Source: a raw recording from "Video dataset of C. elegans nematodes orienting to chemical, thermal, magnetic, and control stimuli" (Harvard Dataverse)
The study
The authors filmed groups of worms in chemical, thermal or magnetic gradients and in controls, and tracked animal centroids to compare migration strategies.

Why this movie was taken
It is one of many repeat assays, not chosen for what it shows. Wild-type (N2) day-1 adults, nominally 20-30, raised at 25 C, were placed together in a droplet at the centre of a 10 cm square of agar, at about 23 C. A 0.5 C/cm gradient (20 to 25 C edge to edge) was present throughout; its direction in the image is unknown. Worms can crawl away only once the droplet is absorbed, at an unrecorded time. Single greyscale USB-microscope view, no fluorescent marker: worms are small bright curves that merge when clumped and may leave or re-enter. Only the central ~36 mm is seen (about 56 µm/pixel, inferred). 360 frames, 5 s apart, about 30 min (inferred; no clock). Undulations are not resolved. Background subtraction dims static features and long-stationary worms and leaves dark halos around clumps. Fixed lines or rings are taken to be plate features, reflections or pen marks.

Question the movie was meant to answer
How, if at all, do the worms move from the release point over time in a thermal gradient, and do they share a direction?

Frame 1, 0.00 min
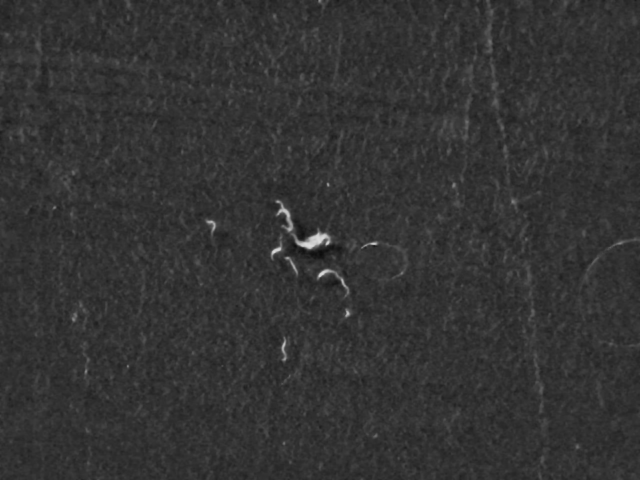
About 20-30 *C. elegans* adults are starting to leave a shared release point on agar. Each crawls by passing dorsal-ventral bends along its body-wall muscle, and steers by curving its path or by reversing and making sharp turns. In other work, the paired AFD neurons in the head detect changes of about 0.01 °C through receptor guanylyl cyclases and cGMP-gated channels, store a memory of cultivation temperature, and drive AIY and other interneurons that bias runs and turns. Worms raised at 25 °C and released near 22.5 °C might therefore seek warmth, although warm-seeking is often weaker and more condition-dependent than cold-seeking. Removal from food also triggers turn-rich local search, and touch within the group can provoke reversals, so spreading alone would not show thermotaxis.

Release is already under way: several worms remain massed in a clump where individuals cannot be counted, others lie just outside it, and two separate animals are about 6 mm away. At typical crawling speeds, that distance takes roughly a minute, so at least these worms were probably free before filming began. The early leavers lie in more than one direction, but a single frame cannot reveal headings, and the warm side is unknown. The bright arc on the faint ring may be a worm or a plate feature.

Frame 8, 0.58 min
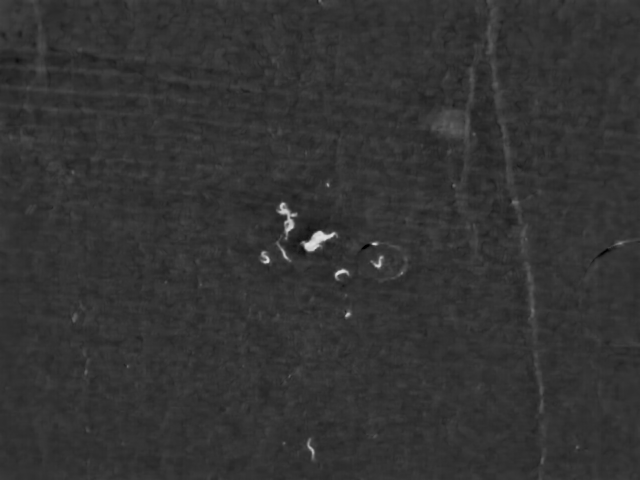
The worms are behaving as individuals rather than as a group with one heading. One animal makes a sustained outward run, covering about 6 mm in 35 s (roughly 160 µm/s), with its body-wall muscle wave driving it forward almost uninterrupted. The other early separate worm does the opposite: it crawls back about 4 mm and rejoins the chain beside the clump. Its hooked posture at the start suggests it may have been turning, though 5 s sampling cannot show whether a reversal came first. Such returns fit turn-rich local search after removal from food.

Near the release point, two worms lying end to end separate. One crawls across the ring while its partner stays strongly curved in place, and another worm meets and leaves a nearly stationary neighbour, so contact may be slowing dispersal. The main clump persists. The arc on the ring stayed fixed, so it is probably a plate feature. One outward run cannot reveal thermotactic bias.

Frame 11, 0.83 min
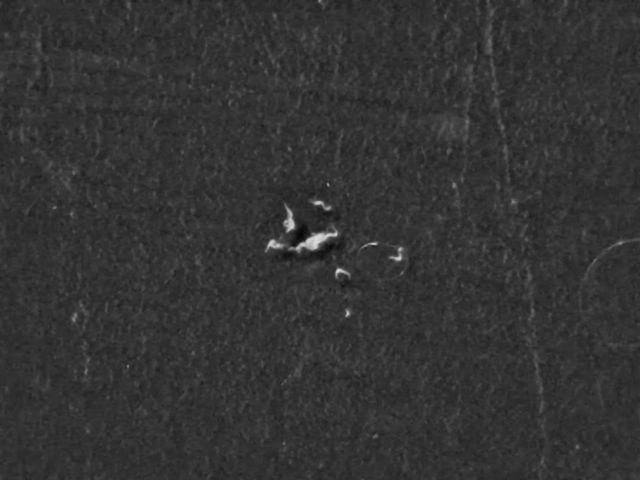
Leaving and regrouping continue side by side, so the worms still share no visible heading. The long-distance runner keeps its course at roughly 0.9 mm per 5 s, about 180 µm/s, and leaves the field. Its body-wall wave apparently drove it forward with little interruption.

Another worm pulls free of the chain, moving outward as the chain's looped upper end opens. It then swings its body axis through a large angle and skirts the clump instead of continuing away. That fits steep curving or a reorienting turn, both typical of local search. The worm inside the ring advances only about 1 mm in 15 s and finishes sharply bent at the far edge, probably starting a turn.

Beside the clump, two worms meet end to end, then join up with worms extending from it. The clump stretches rather than disperses, which favours contact as a brake. The curved worm nearby flexes but stays put. None of this separates thermotaxis from local search.

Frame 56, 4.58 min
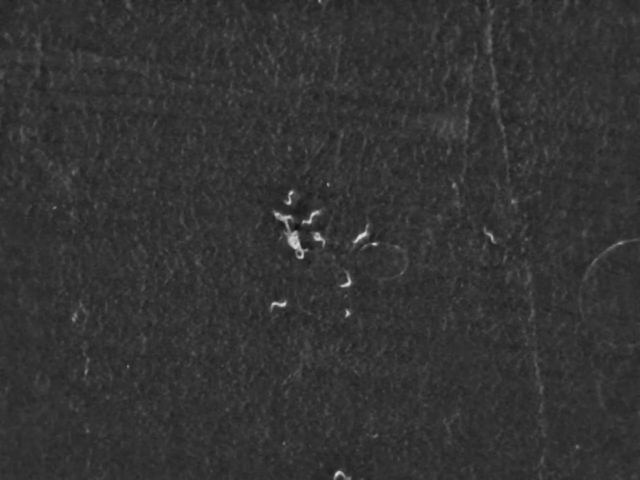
The clump is loosening, but the freed worms mostly search near the release point and still share no heading. By 4.58 min the two thick masses have thinned to a smaller tangle with a tightly looped body at one end, while several neighbours have become separable.

One worm, probably the one last seen inside the ring, drifts outward only about 6–7 mm in 2.5 min before edging back, so frequent turning or pausing probably consumes much of its locomotion. Another leaves the clump by 2.67 min but lingers beside the ring. A third takes a different direction below the clump. Near the edge of view, a worm comes inward, then heads back toward the edge; it may be the earlier runner.

The isolated curved worm repeatedly changes its bend without advancing. Contact therefore cannot explain every delay. Residual liquid is possible, since C-shaped bends resemble swimming, but injury could do the same. Local search explains this mixture without requiring thermotaxis.

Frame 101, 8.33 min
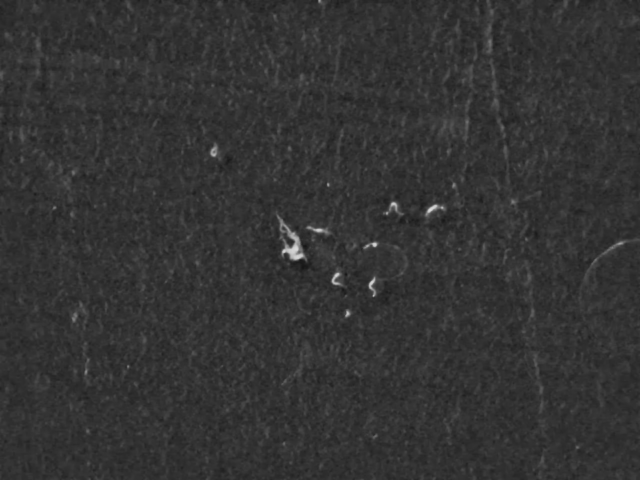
The worms remain in local search, and the clump's loosening at 4.58 min was temporary: by 5.17 min several separable neighbours had merged back into it. The clump then stretches, splits into connected knots and is compact again by 8.33 min. The worm below it also turns back and probably rejoins.

Touch may release worms as well as hold them. The worm beside the ring keeps its place and posture until another reaches it around 6.5 min, and afterwards both move off, one ending across the ring. Touch neurons driving arousal could explain this, but a spontaneous end to its pause could too.

One worm travels about 5 mm outward from 5.83 to 7.08 min, then makes little progress and ends tightly looped, consistent with an omega turn. On the opposite side, the worm that had strayed farthest comes back inward. The isolated curved worm still flexes with little displacement, favouring impaired propulsion over a simple pause. The worms' opposing paths show no common thermotactic heading.

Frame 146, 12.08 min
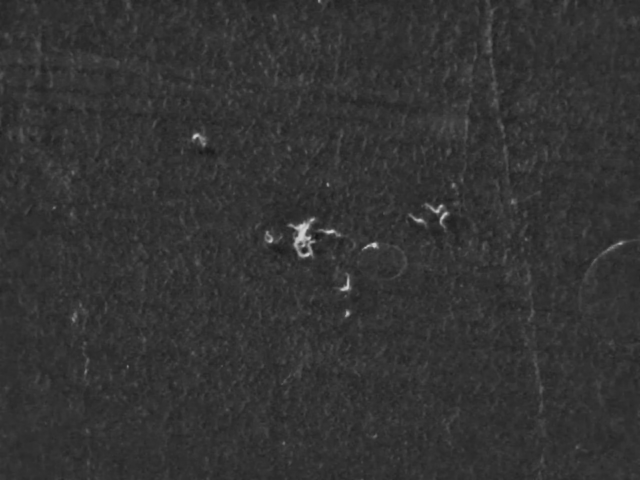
The worms are still searching locally with repeated reorientation, and the three on one side come together instead of moving on. One crawls outward about 5.3 mm until 10.83 min, heads back by 11.50 min at roughly 110 µm/s, and becomes the third worm beside the other two at 12.08 min. The second arrival is probably the worm that had been below the ring. Contact or secreted cues might hold them together, but chance meetings during turn-rich search could too. A reversed outward run argues against a steady heading up or down the thermal gradient.

The clump contracts into a ring by 10.83 min, then opens into branches. Capillary attraction in a shared water film could pull the bodies together while their muscles work against it. Two worms peel off its outer side, but one rejoins and the other stays nearby, ending coiled.

The worm far above the clump shifts only about 1 mm in all and stays compactly bent for over a minute, so a single omega turn no longer explains its delay. The isolated curved worm still flexes in place.

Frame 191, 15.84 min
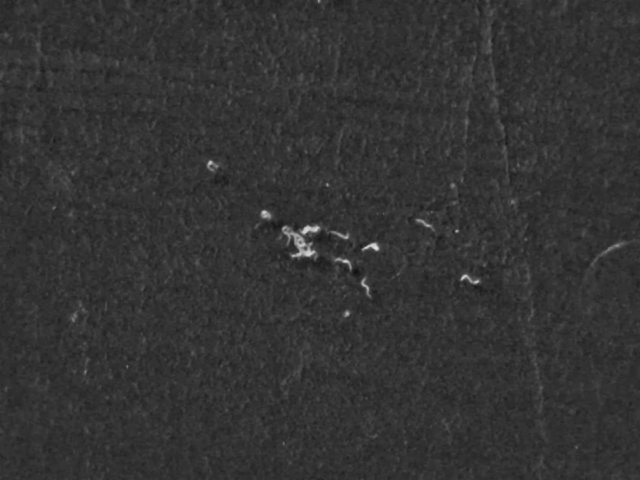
The worms keep searching locally, and the gathering beside the ring breaks up in opposing directions. One of its three members crawls nearly 4 mm outward by 12.67 min and probably returns by 14.00 min. By 15.17 min one worm has crossed back to the ring while another is outward again. The third barely moves or changes posture as neighbours come and go, so nearby activity does not reliably arouse a resting worm. Any attraction is too weak to hold the group, and the split again shows no shared thermotactic heading.

The isolated curved worm hooks at 14.00 min, then forms a travelling-type S shape and leaves its old spot, probably toward the clump. My earlier reading of lasting impaired propulsion was therefore too strong; a prolonged pause or a drying water film fits better.

The far worm above the clump shuttles in, out and in, shifting only about 1.7 mm, probably through repeated reversals. The clump stretches and sheds separable bodies, but several remain looped together.

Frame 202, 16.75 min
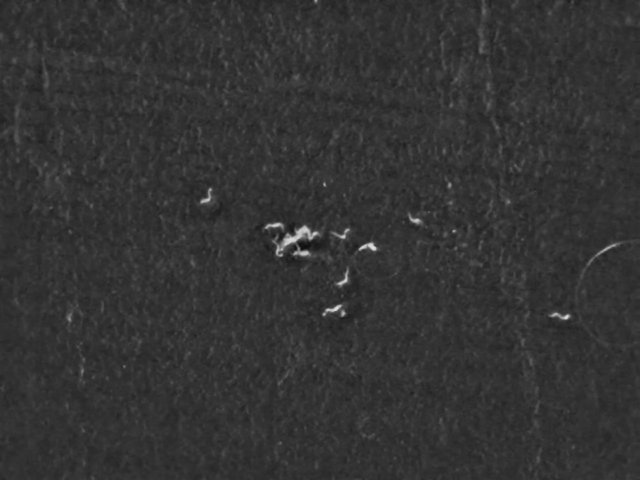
Local search continues, but one worm now switches to a sustained run. The animal outward of the ring first makes little headway and briefly becomes compact, consistent with a turn, then travels about 5 mm in 45 s (roughly 115 µm/s), away from the clump. Command circuits probably shifted from turning to forward drive, but a thermal cue cannot be separated from spontaneous escape, since no other worm follows.

The far worm above the clump uncoils and crawls about 1.5 mm around it rather than outward, then slows. Below the clump, another worm hooks and departs on a new heading, covering about 2 mm.

The resting worm beyond the ring begins bending near 16.6 min with no worm touching it, so its activity can resume without contact. Its first hook comes just before the whole view jumps by about 0.2 mm between 16.67 and 16.75 min, as if plate or camera were bumped, so the visible jump did not start it. The other worms do not fold together at the jump. A worm between the clump and the ring only flexes one end and stays in place.

A compact worm beside the clump opens out and joins it. Entangled bodies then spread into branches and partly draw together again, showing they remain active without dispersing.

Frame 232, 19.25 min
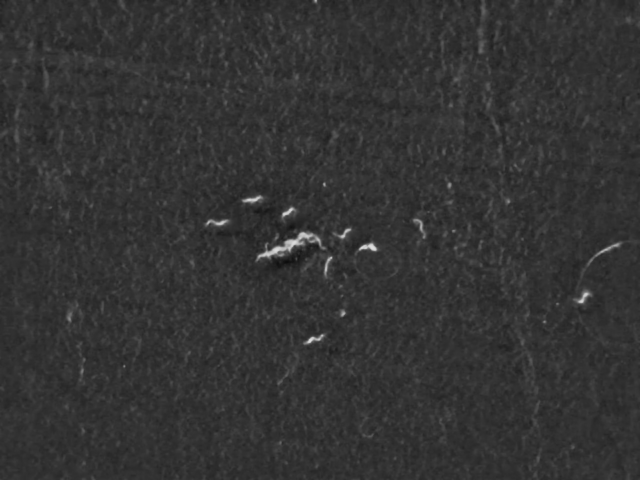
Outward movement keeps giving way to reorientation. The worm that made the sustained run halts for about two minutes, compact and shifting only slightly, then advances about 2 mm farther outward by 19.25 min. That makes the earlier switch to forward drive only temporary. As it leaves, it drops two bright spots that lose about half their contrast within 20 s. Eggs should not fade, so dents in the agar or its water film are likelier.

The worm below the clump goes about 3 mm outward, then hooks and coils in one place from 18.00 to 18.84 min before heading back. An omega turn normally takes seconds, so repeated turns or a pause probably prolonged this. The far worm moves outward, bends sharply at 18.00 min and returns toward the clump.

The clump contracts, then radiates individual bodies at 18.42 min. Two worms separate by 18.84 min, one continuing outward and the other lingering nearby, while the rest draw into an elongated bundle, as capillary attraction could produce. The worm beyond the ring flexes but scarcely advances, so renewed bending did not mean renewed travel. The worm between the clump and the ring holds its place and nearly its posture; quiescence or injury could explain this. Headings remain mixed, without evident thermotactic bias.

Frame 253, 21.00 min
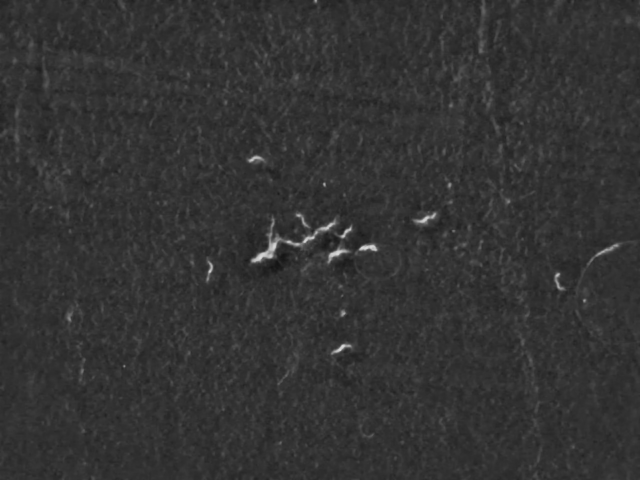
The worms keep reorienting rather than committing to a direction, and one gives a clear sign of a pirouette, a reversal coupled to a deep turn. The worm below the clump hooks, heads outward about 2 mm until 20.42 min, then is found tightly coiled about 1.2 mm back along its path 15 s later. By 21.00 min it lies extended on a different axis. A reversal followed by an omega turn fits, though its head cannot be identified. The worm near the outer arc also loses its outward course, shuttling along the arc before moving inward; the two spots it left have vanished by 19.92 min, which rules against eggs.

Above the clump, two worms meet, then part: one probably rejoins the clump, while the other loops briefly and crawls outward. Contact is thus only a transient hold here. The clump separates, tangles into loops and opens into a branched chain, so its members remain active but entangled. The still worm between the clump and the ring scarcely changes as neighbours move close by, which strengthens the case for quiescence or injury. The resting worm beyond the ring holds its posture until about 20.6 min, then swings its body axis with no neighbour touching it. Opposing headings still show no shared thermotactic bias.

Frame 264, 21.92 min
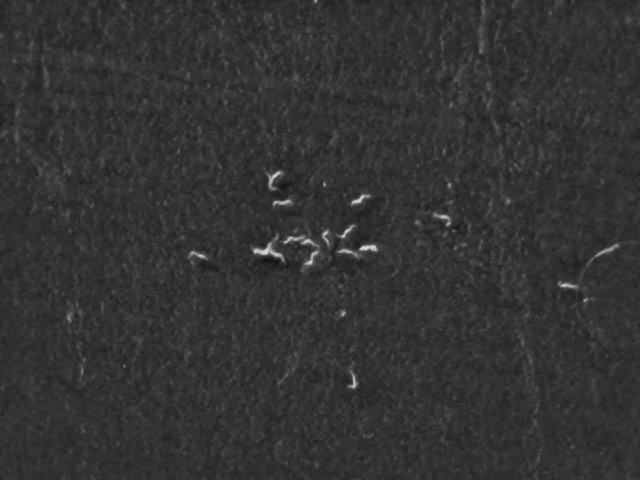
The clump is coming apart into individual worms, but separating does not make them disperse. The branched chain breaks into separate bodies by 21.34 min, and although some touch again by 21.92 min, only small tangles remain. If a shared water film held them, drying may have weakened it, though earlier loosening reversed.

Reorientation still dominates. The far worm above the clump coils for at least 15 s, then uncoils back toward worms coming outward; it probably overlaps with one by 21.92 min. The worm on the clump's outer side also coils, then shifts about 1 mm farther out. Independent turns explain this better than a shared thermal cue, since the animals leave in different directions. Near the outer arc, another worm crosses the arc, bends sharply and comes back. The worm below hooks and heads outward, but at only about 40 µm/s after 21.34 min.

The resting worm beyond the ring now advances roughly 1 mm, so its inactivity was reversible. The worm between the clump and the ring stays still despite the nearby breakup.

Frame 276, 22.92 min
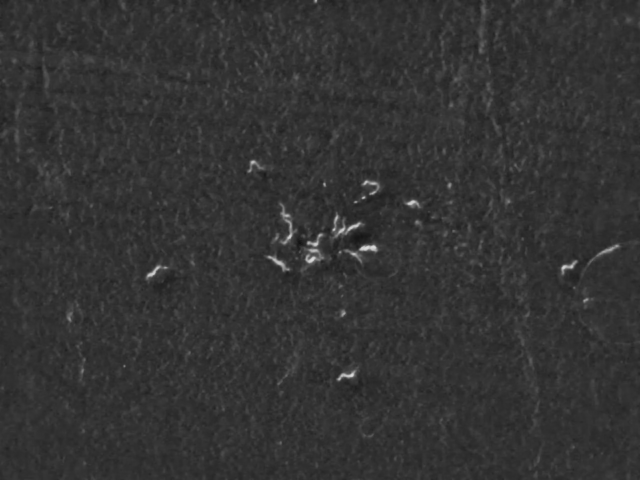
Reorientation still limits dispersal, but now the outcomes visibly differ. The two worms overlapping above the clump part in opposite directions: one coils briefly and crawls outward, while the other returns to the clump. A neighbouring worm curls into a tight loop from about 22.6 to 22.75 min and then probably heads back too. The lower worm bends deeply and ends on a new axis with almost no displacement. By contrast, the outermost worm beside the clump hooks, then holds an outward course at only about 45 µm/s.

The formerly resting worm beyond the ring travels about 1.7 mm inward, mostly after 22.5 min, so its locomotor drive has recovered. The worm between the clump and the ring remains still even when others come to lie end to end with it.

In the clump, bodies line up side by side, then fan out without re-forming a dense mass, which favours weakening adhesion, perhaps as a water film dries. One worm above it leaves a fixed dotted trail, probably marks in the agar, though eggs are possible. Headings remain opposed, giving no sign of shared thermotaxis.

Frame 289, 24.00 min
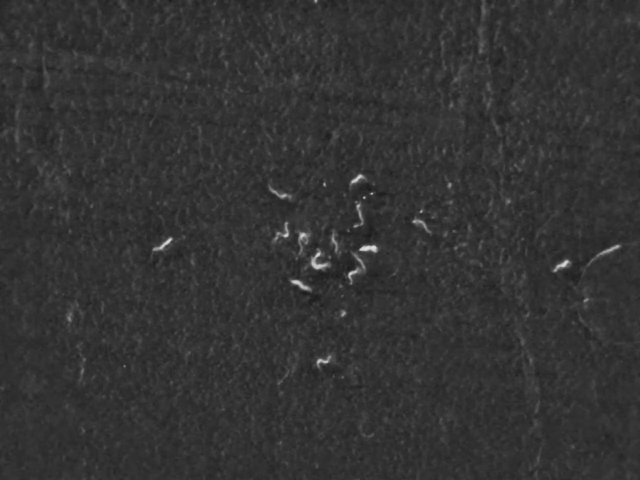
The clump is now mostly separate worms, yet reorientation still cancels their outward progress. The central worms reconnect into a chain until about 23.25 min, then come apart; by 24.00 min only small contacts remain, including a tightly curved tangle. Most stay within a few millimetres, so adhesion can no longer be the main limit on dispersal. Frequent turning explains this better.

The outermost worm beside the clump loses its outward course: it coils tightly at 23.25 min, returns inward roughly 1 mm, hooks at 23.84 min and points outward again. Two deep bends within a minute fit repeated reversal-turn bouts. The far worm above bends at 23.67 min, then heads back at about 85 µm/s. The lower worm drifts sideways and slightly inward.

The long-still worm between the clump and the ring bends from about 23.2 min and crawls roughly 1.3 mm toward the dotted trail by 24.00 min, so its stillness was reversible quiescence rather than lasting injury. The trail's maker crawls off, leaving marks roughly 0.55 mm apart, close to an undulation wavelength. The marks fade over this minute, so body-bend imprints seem likelier than eggs. No shared thermotactic heading appears.

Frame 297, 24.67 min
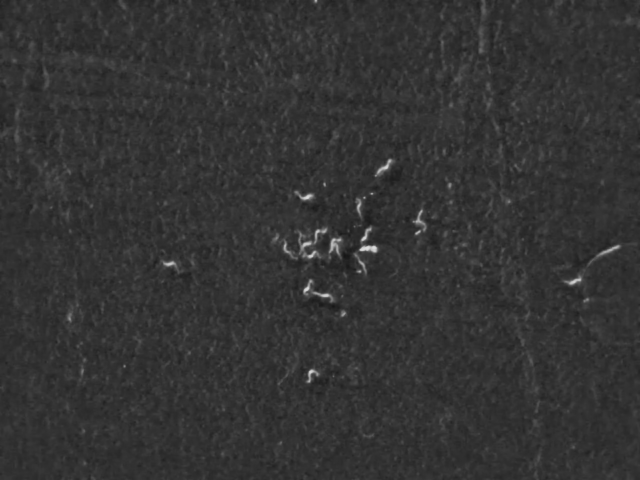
Reorientation dominates even among widely separated worms, and five of them bend deeply within about 20 s. Around 24.25 min the outermost worm beside the clump hooks, the lower worm coils, the worm above the dotted trail compacts, and the worms beyond the ring and near the outer arc also hook. A shared jolt could do this, since in other work plate taps make worms reverse through the touch receptor neurons. But the plate does not visibly shift now, its 0.2 mm jump near 16.7 min drew no burst of folding, and no more bodies are compact than frequent independent turning would give. Coincidence is the simpler reading.

They leave on different axes. The outermost worm turns inward, the upper one crawls outward at roughly 60 µm/s, the lower one drifts only about 0.5 mm and hooks again, and the worm beyond the ring re-aims with little displacement. No shared thermal heading appears.

The central worms partly regroup as a hooked neighbour crawls in, but they remain a loose, individually visible group. The worm that left its resting place near the ring now lies extended by the dotted trail, while another crawls up to the ring's rim.

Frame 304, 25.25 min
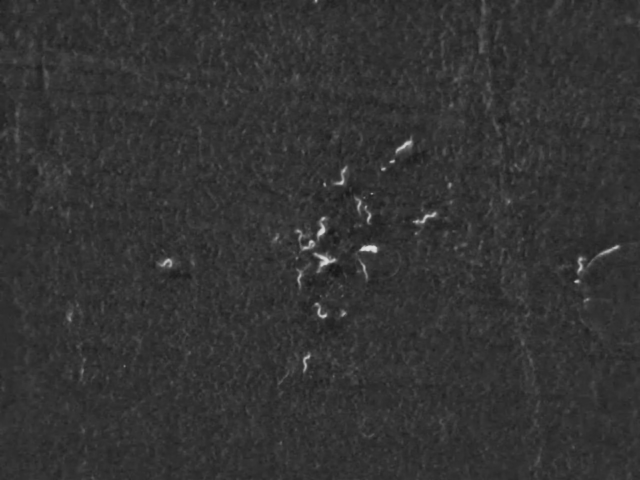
Deep turns keep cancelling outward progress, but they are now out of step. The lower worm hooks, coils by 24.75 min, opens gradually and heads inward about 0.7 mm. The outermost worm beside the clump moves slightly inward by 24.84 min, shifts back outward, then coils at 25.17 min, as a reversal followed by an omega turn would produce. With no renewed synchrony, the earlier cluster of turns looks more like coincidence than a shared jolt.

Contact proves brief for several animals. Two worms below the clump cross and part; one goes back to it while the other stays curved. The worm that reached the ring's rim crawls off to lie beside the one resting by the dotted trail.

The upper worm crawls outward until about 25.00 min, then nearly stops, leaving marks roughly 0.7 mm apart. A second spaced trail strengthens the body-bend imprint explanation. The central worms bunch briefly, then separate into small tangles. Headings remain mixed, without visible thermotactic bias.

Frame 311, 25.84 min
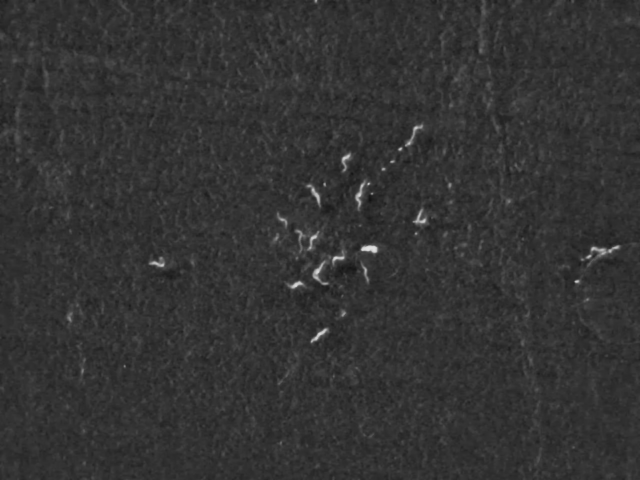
For the first time, several dispersed worms share a component of heading, though for only half a minute. Worms above the clump crawl outward, one about 1.8 mm, while the lower worm comes inward about 1.7 mm, roughly parallel to them. Another skirts the clump at about 100 µm/s, also toward the upper side. At 0.5 °C/cm, 2 mm along the gradient would change temperature by 0.1 °C, enough for AFD to sense. But the warm side is unknown, and random search could briefly align headings.

Others break the pattern. The central tangle stretches into a chain and splits, one part extending the opposite way. The outermost worm uncoils, moves outward, then edges back. The worm beyond the ring folds sharply within 5 s, as an omega turn would.

Two worms above the clump cross and stay in contact, so not every encounter is brief. The upper trail gains marks behind its crawling maker, supporting body imprints.

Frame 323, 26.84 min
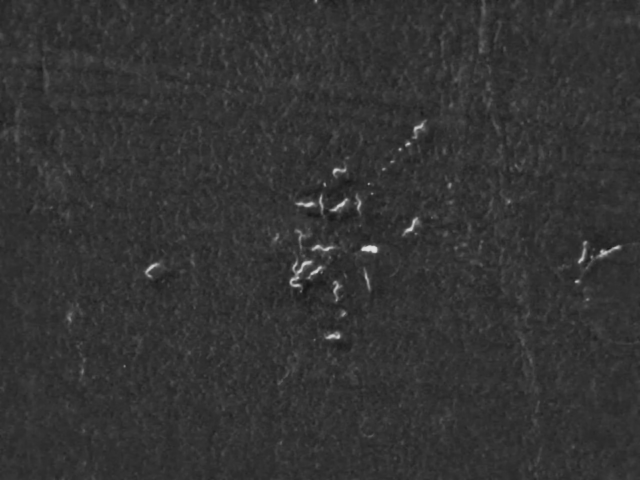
The brief shared heading does not last: reorientation cancels it, so it gives little support to thermotaxis. The lower worm stops coming inward, coils at 26.50 min and ends about 0.8 mm sideways. Above the clump, the highest worm bends and edges back toward the group, while the crossing pair parts, so their hold was also temporary. Another two bodies that had overlapped separate after 26.00 min, leaving neighbours on clearly different axes.

The outermost worm coils, opens, bends again and changes axis with little displacement, consistent with repeated reversal-turn bouts. The worm beyond the ring stays folded until about 26.4 min, then uncoils and crawls roughly 0.6 mm inward. Its fold therefore outlasted a single omega turn.

Central worms separate, then several regain contact on one side as a neighbour hooks inward and probably joins them. Touch or a residual water film could help gather them, but chance meetings during local search would suffice. The upper trail-making worm barely advances.

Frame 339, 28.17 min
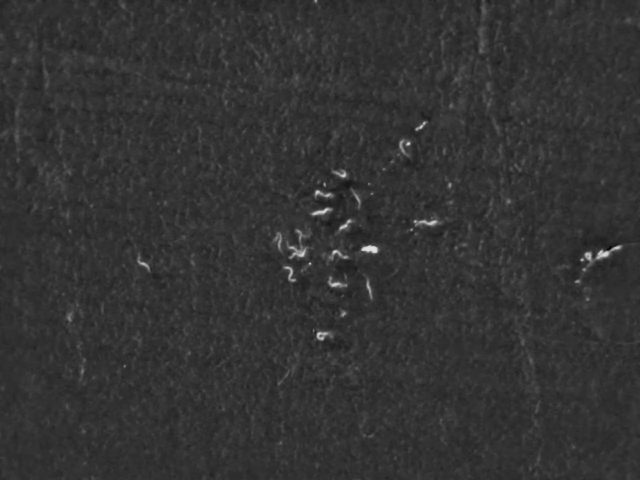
Local search persists, with reorientation again redirecting travel rather than building a shared thermal heading. The upper trail-making worm advances slightly, then by 27.50 min is looped back along its trail. It twists there and ends hooked about 1.2 mm inward, as a reversal followed by a deep turn would produce. A bright, worm-like mark stays at the trail's end after it leaves, probably agar deformed while it lingered, though eggs remain possible because this mark does not fade as the trail spots do.

A thin, straight body beside the ring slides slowly along its own axis with no visible bend. It could be a worm with very shallow undulations, or an inert one drawn along by a drying film.

The worm beyond the ring hooks, then moves about 0.9 mm outward, while the lower worm extends, hooks and coils about 0.7 mm sideways. The outermost worm uncoils and ends up crawling slowly outward on the opposite side.

Above the clump, worms meet, overlap and separate into two nearly parallel bodies. The central worms spread apart except for a small tangle, again showing that contact is temporary and separation need not produce dispersal.

